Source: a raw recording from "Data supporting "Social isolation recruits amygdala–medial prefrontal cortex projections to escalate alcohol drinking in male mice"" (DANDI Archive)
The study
The authors image neurons of the basolateral amygdala or medial prefrontal cortex in male mice with a head-mounted miniscope, before or during social isolation, in a cued two-bottle drinking task or a resident-intruder task. They ask how isolation and the amygdala-prefrontal pathway affect alcohol drinking and neural responses to alcohol and social contact.

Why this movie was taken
It is one of many recordings, from a drinking session (15% alcohol versus water) before isolation. Mouse Cohort9-M5-2 (P82) moves freely; its basolateral amygdala is imaged by one-photon miniscope through a GRIN lens. GCaMP7f brightens when a neuron is active. Left: background-filtered fluorescence. Right: each pixel minus its own 25th percentile in the clip (a difference, not dF/F; black is at or below baseline). The clip is an excerpt, 0 to 59.7 s, 200 frames about 0.3 s apart, each averaging 3 raw frames. Cue light at 9.8 s (trial 3 of 30) signals about a minute of access to both bottles. Alcohol licks: 3 from 49.1 to 49.4 s, 1 at 52.0 s; no water licks recorded. Motion and bleaching were not corrected for this clip; scale unknown; the picture may be rotated or mirrored. It was not chosen for its content and may be uneventful.

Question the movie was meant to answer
Does activity of amygdala neurons change around the cue or alcohol licks, and if so when and in which parts of the field?

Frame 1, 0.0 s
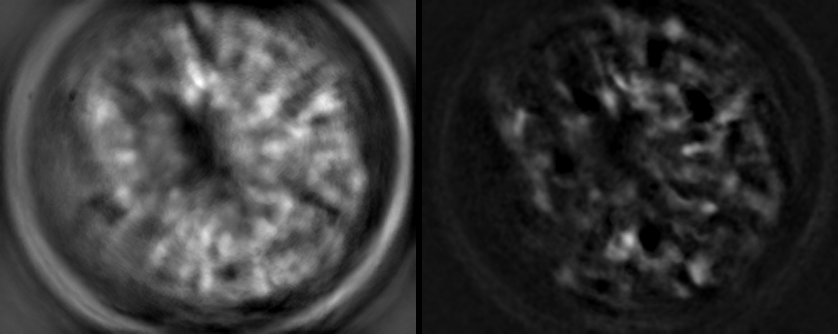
The basolateral amygdala links sensory events to their value. In other work its principal neurons, mostly glutamatergic and held sparse by local interneurons, combine cortical and thalamic input and project to prefrontal cortex, nucleus accumbens and central amygdala. When a neuron here spikes, calcium enters through voltage-gated channels, GCaMP7f binds it and brightens, then fades over a few hundred milliseconds or longer after a burst. The recording can therefore show whether cells are recruited by the cue light at 9.8 s, when both bottles become available, or by the alcohol licks about 40 s later.

Before the cue, the tissue is not silent. Scattered compact patches, probably single somata or small overlapping groups, sit above their own baseline, including a cluster in the lower field and an elongated one right of centre. Between them much of the field is near baseline, which fits patchy ongoing activity, though one frame cannot separate firing from brain motion or early, unbleached signal. Several rounded black patches are at or below their 25th percentile; they may be cells quiet now but brighter later, or dips made by filtering beside active neighbours. The dark streaks through the fluorescent tissue are probably blood vessels absorbing light, useful landmarks for judging motion.

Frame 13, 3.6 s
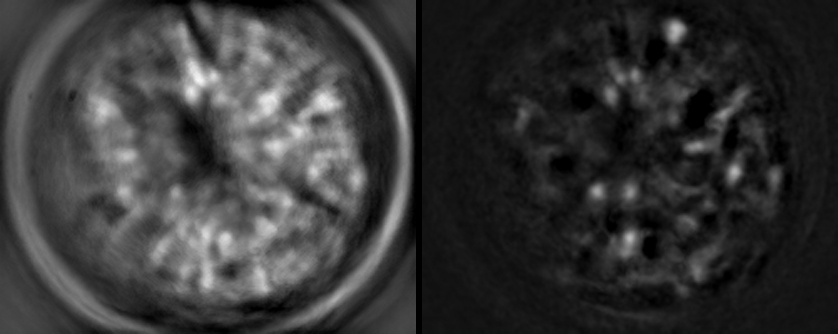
A few amygdala neurons are becoming active on their own, about six seconds before the cue, while the rest of the field does not join them. Two neighbouring round spots in the lower centre, faint at first, emerge from about 1.8 s and keep brightening. A compact spot at the upper edge and another near the right margin also climb over two to three seconds. GCaMP7f rises much faster than this after a single spike, so these cells probably fire repeated spikes or bursts, with calcium entering faster than it is cleared. The lower cluster stays above baseline but is dimmer at the end, so cells are not changing together.

The fine streaks come and go together, largely weakening at 1.2 s and again at 3.6 s, which fits small brain shifts. Some of the patchy activity described earlier, especially the elongated shapes, was therefore probably motion. The round spots grow through those shifts, making real calcium rises more likely.

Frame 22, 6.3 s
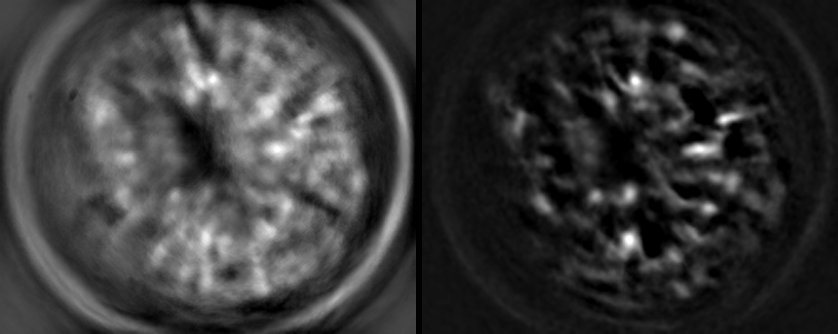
Several amygdala neurons become active one after another before any cue, although the abrupt change at about 6 s is mostly tissue shifting. Bright and dark bands appear side by side across the field while the lens rim stays almost still, so the brain is sliding slightly beneath the lens, and it reverses direction between 5.4 and 6.3 s. The mouse is probably moving its head.

Beneath that, cells keep separate time courses. The bar right of centre starts to brighten by about 4.8 s, before the large shift, and at 6.3 s is about twice as bright as when the tissue last lay in the same position, near 2.7 s. A neuron there is therefore probably active, not merely displaced. An upper-central spot, the right member of the lower-centre pair and a small round spot to its right also gain. The lower cluster dims, then jumps at 6.0 s, but only to near its earlier brightness for that position, so most of its swing is motion. The neuron at the upper edge, brightest near 3 s, loses part of its signal over two to three seconds; its firing may be tapering, or calcium may be clearing slowly.

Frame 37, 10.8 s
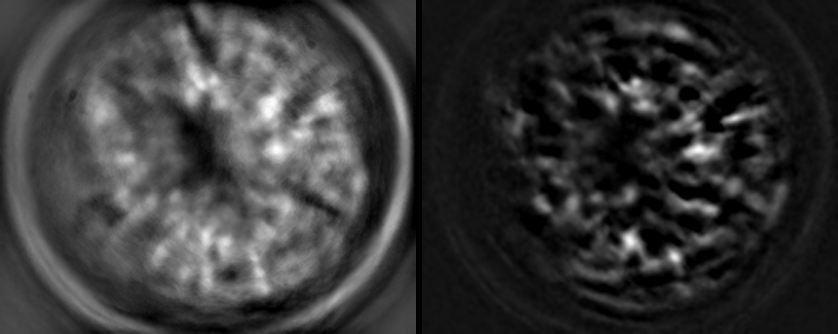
The cue light at 9.8 s brings no field-wide amygdala response within its first second, but a cell just left of the lower-centre pair begins to brighten. It emerges faintly by 10.2 s, before the tissue moves, and is climbing steeply by 10.8 s, so calcium entry is likely; one trial cannot tie it to the light. A second cell above it starts with the tissue shift at 10.5 s and is less secure. Elsewhere the field at 10.2 s looks much as it did at 9.3 s. The sharp change that follows is mainly displacement, with paired bright and dark bands across the tissue. The mouse may be orienting to the light, but its behaviour is not visible here.

Much of the brightest activity precedes the cue. The right-of-centre bar stays near its peak from about 6.3 s through small changes of position, which supports an active neuron, and a patch above it strengthens between 7.8 and 9.3 s. The lower-centre pair gradually dims. The small spot to their right now ends a curved streak and stretches during the shift, so firing and displacement are mixed there.

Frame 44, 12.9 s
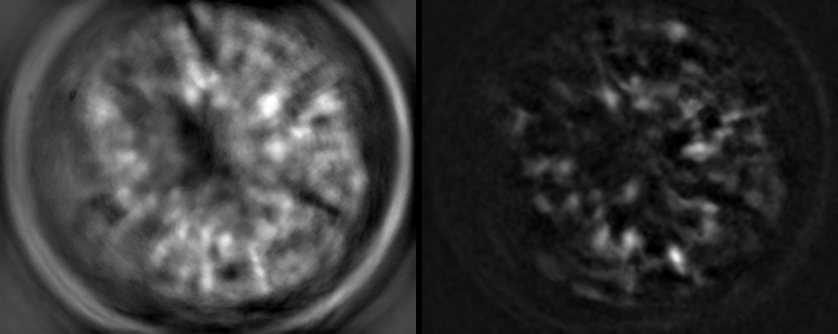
A scattered set of amygdala neurons brightens in turn about 0.5 to 3 s after the cue, mainly across the left and lower field, while the tissue settles back from its shift. The cell just left of the lower-centre pair peaks near 11.1 s, another above it near 11.7 s and a patch at the lower edge near 12 s; a patch beside the lower cluster and a cell at the lower right are rising by 12 to 13 s. The displaced position holds until about 11.4 s and its bands fade by about 12 s, yet these sites stay bright. They are also brighter than when the tissue lay in the same position at 7.5 to 9 s, so displacement alone does not explain them.

About ten sites gain, against one or two in the seconds just before the cue. This could be a staggered response to the light or activity linked to movement. However, about six sites also rose near 5 to 6 s with no cue, so chance remains possible on one trial. Meanwhile the upper-central spot and the right-of-centre bar dim, so the population changes its membership rather than rising as a whole.

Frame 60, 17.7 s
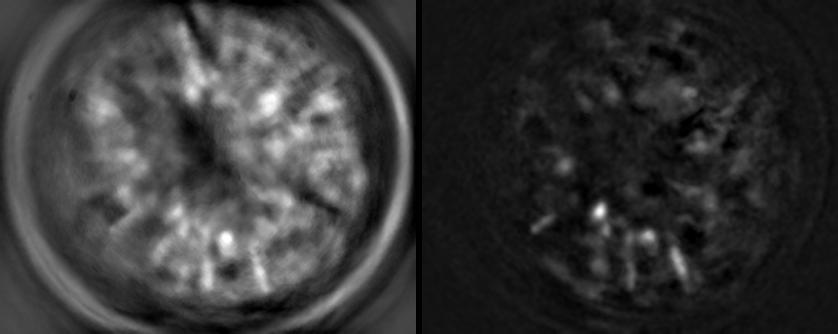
One amygdala neuron, or a tight group, becomes strongly active about 4 to 7 s after the cue, and outshines the scattered cells that rose soon after it. A compact spot just above and left of the lower cluster takes a small step near 11.7 s, climbs again by 13.8 s, is near its peak by 16.2 s and is only slightly dimmer at 17.7 s. It keeps its place and shape through the brief tissue shifts at 14.4 and 16.8 s, making it a secure candidate for true calcium activity. The slow rise suggests repeated spiking. It precedes the first recorded lick by over 30 s, so it cannot be a response to those licks; a link to the cue, approach or spontaneous firing remains open.

Another spot, between the two lower bars, emerges from 16.2 s, less securely. The lower-edge patch dims gradually over several seconds, as a calcium signal would, although its outline stretches into a bar as the tissue moves. The cell just left of the lower-centre pair has largely faded, and the right-of-centre patch fades too.

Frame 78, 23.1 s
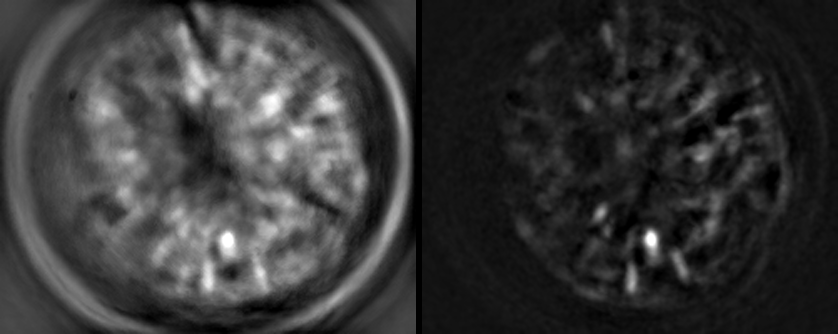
Activity is passing from one small set of amygdala neurons to another. The spot between the two lower bars, tentative at 17.7 s, climbs in steps to become the strongest signal by about 19.5 s and is still bright at 23.1 s. It fills the display range from then on, so the moment of its peak cannot be read. It keeps its compact shape and is also brighter in the filtered image, so its earlier reading is now much firmer: one neuron or a tight group is probably firing repeatedly. Meanwhile the cell that led at 16 s dims over about five seconds. GCaMP7f half-decay is about 0.3 s in mouse visual cortex (PMC10060165), so its firing may have tapered off, but cells in other mice of this study also take about four seconds to fall by half, and slow calcium clearance could produce the same fade. A fainter spot at the left also fades.

The right bar weakens as the left one strengthens near 22 s, which fits a small displacement, as do the streaks across the right side at 23.1 s. The main rise began over six seconds after the cue and well before any recorded lick, so approach or spontaneous firing both remain possible.

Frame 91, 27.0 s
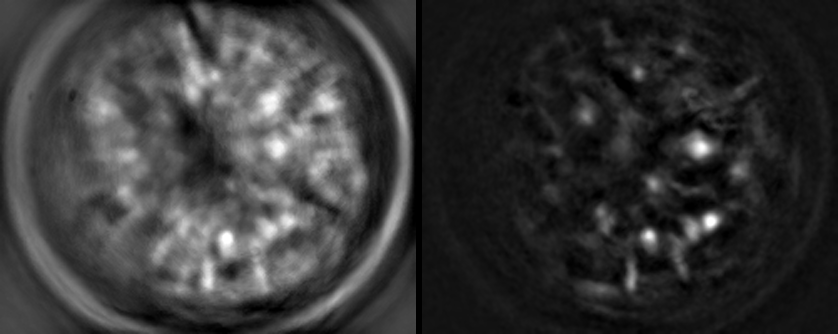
Several amygdala neurons in separate places become active within about three seconds of one another, a brighter joint recruitment than the one just after the cue, though most of the field stays near baseline. A compact cell in the lower right, weakly active near 13 s, emerges by 24.3 s and climbs to about 26 s, joined by a dimmer neighbour. A larger spot right of centre then rises from 25.2 s, steeply after 25.8 s. It occupies the place of the bar that was bright before the cue, so the same neuron or group has probably become active again. Weaker spots appear near the centre, at the right, in the upper left and near the top by 27.0 s.

The two strongest also brighten in the filtered image, and most rise in place as the motion streaks fade, so displacement explains them poorly. The staggered onsets suggest overlapping bursts rather than one synchronous volley, perhaps from shared input during a change in behaviour, or by chance. The cell between the lower bars dims gradually. This is 14 to 17 s after the cue and 22 s before the first lick, so neither is an obvious trigger.

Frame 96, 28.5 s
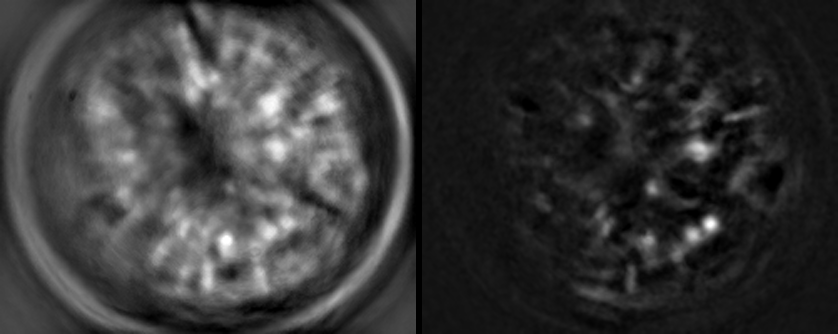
The brief joint recruitment is running down, with amygdala neurons leaving it at different rates rather than switching off together. The large spot right of centre dims only modestly, by about a fifth over 1.5 s. The cell between the lower bars, already declining, falls faster and looks faint by 28.5 s, but the tissue slides back gradually from about 27.3 s, so part of that drop is displacement. The weaker spots at the upper left and near the top also fade, and the central one holds until about 27.9 s before dimming.

The lower-right cell stays bright about four seconds after it emerged. It may still be firing, but cells in other recordings of this study fade over several seconds, so slow calcium clearance after an earlier burst would look similar. Its neighbour becomes rounder and more distinct, perhaps with continued activity of its own.

From 27.9 s a dark patch opens at the right margin beside new streaks, and the right lower bar merges into a slanting band. That is probably displacement, so the neighbour's sharpening and the last part of the fading are less secure. No new cell clearly joins.

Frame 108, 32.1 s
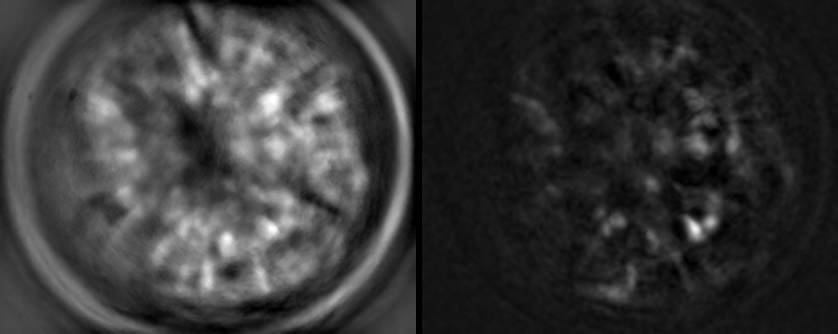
Activity in the lower-right amygdala pair is shifting from one neuron to its neighbour, while most of the earlier joint recruitment runs down. The first cell dims steadily through the whole interval, as its firing tapers or calcium is slowly cleared. Its neighbour holds, matches it by about 31 s and is clearly brighter at 32.1 s, also in the filtered image. Its persistence after the 29.1 s burst of streaks passes makes activity there more secure than my last note allowed. Its slanted shape and dark notch at the end suggest that displacement adds to the final jump.

The large spot right of centre fades over about three seconds, and the central spot lingers dimly. A small spot at the lower left of centre appears by 29.7 s, peaks near 30.3 s and fades, consistent with a brief burst. Faint patches flanking the large spot emerge from about 31 s, but the tissue is shifting by 32.1 s, so they remain tentative. No lick has yet been recorded.

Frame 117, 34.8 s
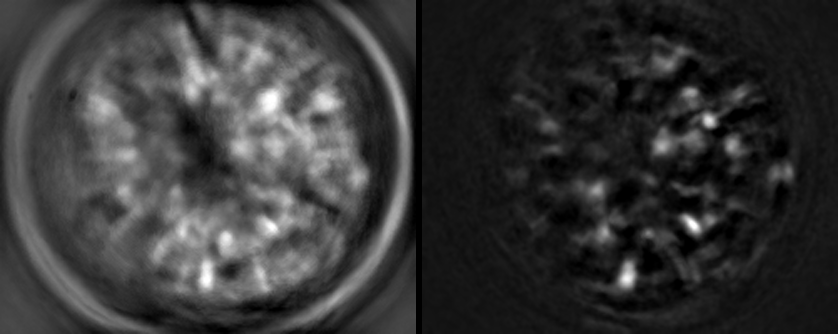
Activity moves to the amygdala neurons flanking the large right-of-centre spot. Both patches that were tentative at 32.1 s strengthen in place through 33.6 s, before the tissue shifts abruptly at 33.9 s, so calcium rises there are now more likely. They then diverge: the right one peaks near 33.6 s and dims, while the left one holds, suggesting separate firing rather than a shared volley. A softer patch left of centre also emerges from about 33 s. It lies where the left member of the lower-centre pair was bright before the cue, so that neuron has probably been recruited again.

The lower-right neighbour fades until 33.6 s, consistent with the end of its burst. Its rebound as a narrow slanting band coincides with the shift, so renewed firing is uncertain. The left lower bar brightens from 32.4 s, also in the filtered image, but its elongated shape and further gain during displacement leave firing and motion mixed. A round spot at the upper right sharpens after 33.9 s beside dark bands, so it is also insecure. The first lick is still over 14 s away.

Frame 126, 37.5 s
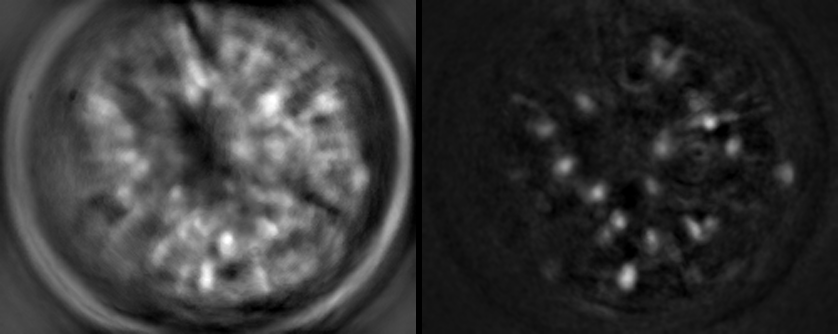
A second spread of activity builds in the amygdala, now mainly across the left and lower-centre field, where neurons join one after another. A rounded cell below the patch left of centre, the site of the brief burst near 30 s, strengthens from about 35 s; a lower-centre cell follows at about 36 to 36.6 s, then cells at the left and upper left climb through 37.5 s, with a dim central one last. They rise at different times and stay compact as the bright and dark bands fade, so calcium entry explains them better than displacement. The stagger again suggests separate bursts, perhaps under shared input. This is about 26 s after the cue and 12 s before the first lick, so the trigger is unknown.

The left-of-centre patch also persists, making activity there more likely, and the left lower bar stays bright as the tissue returns, so its earlier gain was mostly calcium. The left flanking patch dims. The slanting band weakens and separates into two adjoining spots as the tissue settles, so its rebound was at least partly motion. The round upper-right spot outlasts the bands, though an attached streak keeps it uncertain.

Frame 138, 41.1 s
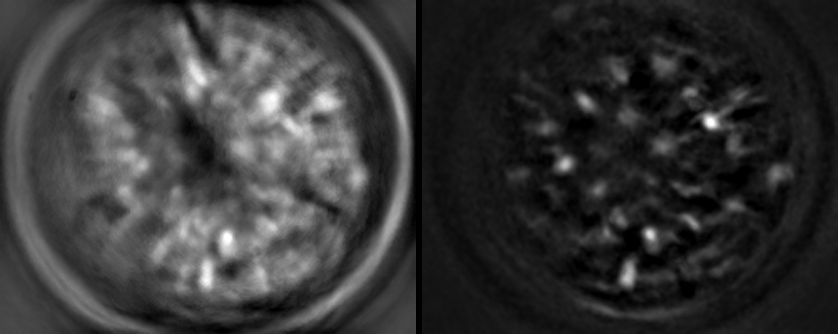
The second spread of amygdala activity is breaking up cell by cell, while the upper-right spot becomes the strongest signal. The left and upper-left cells keep climbing to about 38.7 to 39.3 s, then dim over the next two seconds. The rounded cell below the left-of-centre patch and one lower-centre neighbour are already fading, so these neurons probably stop bursting at different times.

The upper-right spot brightens through 39.3 s, when the streaks partly ease, and peaks near 39.9 to 40.5 s. Calcium entry there is now more likely than my earlier notes allowed, though the attached streak means displacement still contributes. Another lower-centre spot jumps with the tissue shift at 38.7 s beside a dark gap, then fades, so firing and motion remain mixed. A broad, faint patch near the upper centre grows from about 39.9 s, possibly an out-of-focus neuron becoming active. The first recorded lick is still 8 s away.

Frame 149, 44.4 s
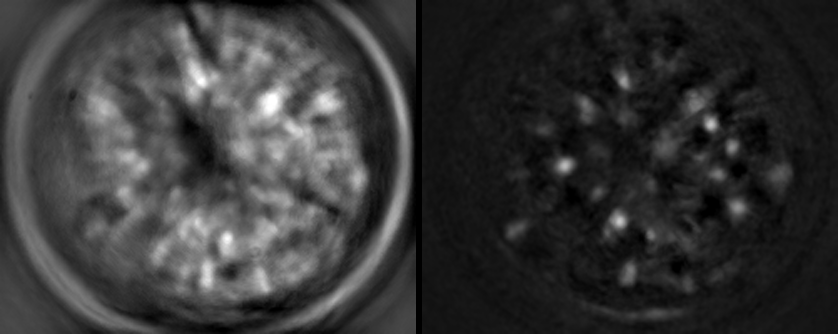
Activity in the amygdala is being handed on again, with a new scattered set of neurons rising on the right and at the edges as the upper-right cell runs down. That cell stays compact when its attached streak nearly disappears at 42.6 s and again at 44.4 s, so its signal is now more securely calcium; it is clearly dimmer by the end, probably because firing is tapering. The left cell does not finish its decline after 41 s: it brightens again near 42.6 s and stays bright, suggesting further spiking.

A small spot right of centre appears by 42.3 s and persists through the streaks. An upper spot climbs to about 43.2 s, and a lower-right one strengthens from 43.2 to 44.4 s, so all three are plausible newly active cells. The lower-centre swap, one spot jumping as its neighbour fades, coincides with the final shift and is less secure, as is a lower-left edge spot that began as a streak. These rises precede the first lick by 5 to 7 s; a link to approach is only a guess.

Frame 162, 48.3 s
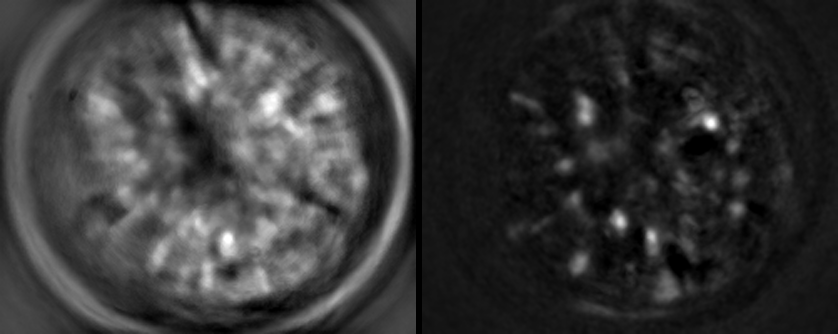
Amygdala neurons that were active earlier are recruited again in the last seconds before licking, along with a few others. Two strong cells lead: the lower-centre spot, which burst near 30 and 36 s, and the compact upper-right cell, which was dimming at 44.4 s. Both climb to about 45.6 to 46.2 s. The lower-centre rise continues well past the tissue shift at 44.4 s, so that jump was more likely calcium than I allowed. This cell then dims over two seconds, while the upper-right one stays bright, suggesting repeated spiking. The left and upper cells run down, and the lower-right one follows after 45.6 s.

A second lower-centre cell grows from about 46.2 s, joined by lower-left and upper-left cells by 47.1 to 48.3 s, and a faint shoulder appears beside the upper-right cell from about 47.7 s. These late rises fall within three seconds of the first lick, so approach is a possible trigger. Dark patches opening beside the upper-right and second lower-centre cells suggest that displacement contributes. The lower-left edge spot stretches back into a streak, favouring motion there.

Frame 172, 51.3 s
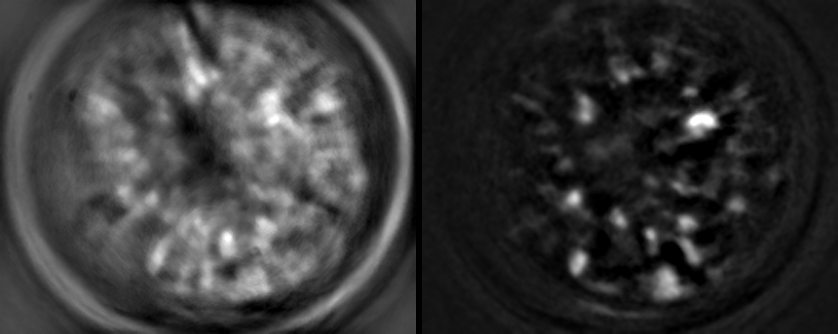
The first alcohol licks (49.1 to 49.4 s) bring no field-wide amygdala response, but a few cells strengthen around them. The faint shoulder beside the compact upper-right cell becomes a second bright spot, climbing steeply from 48.9 s to about 51 s while its neighbour holds steady, until the two form a crescent. The tissue lies in almost the same position at 48.9 and 50.4 s, so sustained calcium entry is the best explanation. Because this rise starts at least half a second before the tongue contacts the spout, approach fits at least as well as taste; licking could prolong it, but one trial cannot show this.

A cell at the left, the site that brightened just after the cue, begins to rise at about 50.4 s, a second after these licks and before the tissue shifts abruptly at 51.3 s, so it is probably a calcium response, with taste, swallowing or movement all possible causes. A patch at the lower edge gains over the same second, and the lower-left cell climbs gradually throughout. Both lower-centre cells dim, the right one mainly after 49.2 s. A slanting band at the lower right grows from about 48.6 s beside a dark gap, mixing firing with motion, and breaks into two pieces with the shift.

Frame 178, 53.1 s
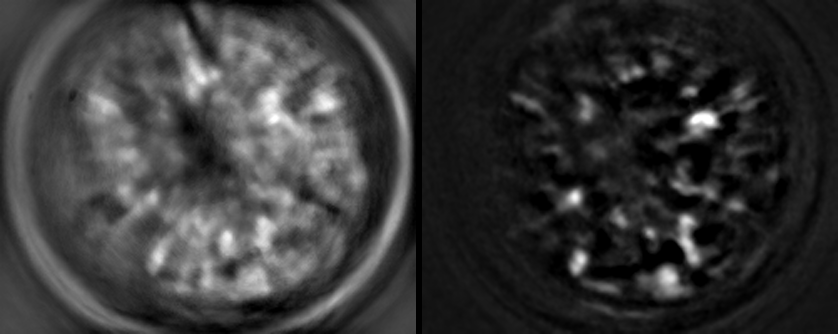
The single alcohol lick at 52.0 s brings no clear new recruitment in the amygdala; the neurons already rising after the first licks mostly carry on. The left cell, which began about a second after those licks, keeps climbing and peaks near 52.2 s, so this lick did not start its rise. At 52.8 s the tissue is back almost exactly where it was at 48.0 s, and the left cell, the new member of the upper-right pair, the lower-left cell, the lower-edge patch and the lower-right band are all brighter than they were then, so calcium rather than displacement explains most of their gain. The upper-right crescent stays the strongest signal through both tissue positions; it fills the display range, so small changes in it cannot be read.

The tissue then shifts back abruptly at 53.1 s, close to its position at 51.3 s. Compared with 51.3 s, the upper-left cell and both lower-centre spots are dimmer, as their earlier activity runs down. The lower-right pieces fuse into a bright band from 51.9 s, straddling the lick; the adjoining dark gap and reshaping with the shift show that motion still changes its outline.

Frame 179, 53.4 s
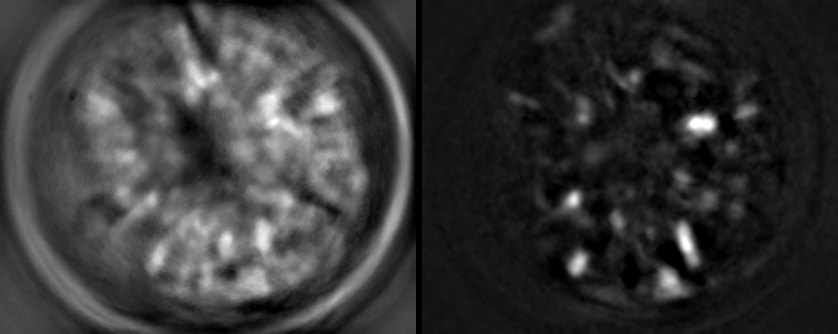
The same few amygdala neurons stay active about 1.4 s after the last lick, and the tissue is still settling from the shift at 53.1 s. The upper-right pair remains the strongest signal. Its crescent resolves into two touching lobes as the dark patch beneath it shrinks and the curved streaks nearby break up, which supports two adjacent neurons with calcium still high. Their apparent gain within 0.3 s is not secure evidence of new spiking, because the whole pattern moved slightly.

The left cell and the lower-left cell also keep their compact form, so sustained activity there remains likely. By contrast, the small spot above the pair disappears and the upper spots weaken along with the streaks, too abruptly for calcium clearance alone, so motion probably produced much of their brightness. The lower-right band straightens into a bright bar beside its dark gap; its outline follows the tissue position, but its brightness has lasted through several such changes, as calcium would. No new cell clearly joins after the lick.

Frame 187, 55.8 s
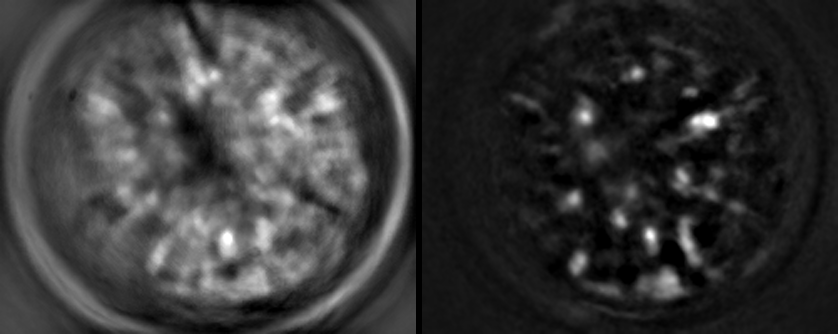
The amygdala hands activity on again 2 to 4 s after the last lick: a scattered set of neurons, several of them active earlier in the trial, rises while cells active around the licks run down. The lower-centre cell beside the slanting bar returns with a small shift at 53.7 s, then keeps climbing to 55.8 s while the surrounding pattern barely moves, so calcium entry from repeated spiking is likely. The upper-left cell follows from about 54.9 s, with smaller rises in its left lower-centre neighbour, an upper spot, a right-of-centre spot and a soft patch left of centre that may be out-of-focus activity.

The left and lower-left cells dim gradually, as expected if firing tapers or calcium is slowly cleared. The lower-right bar also fades while its dark gap persists, which again favours calcium over displacement. The upper-right pair stays strongest, but its left lobe weakens more than its right, supporting two separate neurons. The new rises could follow drinking or the mouse's next action, or be spontaneous.

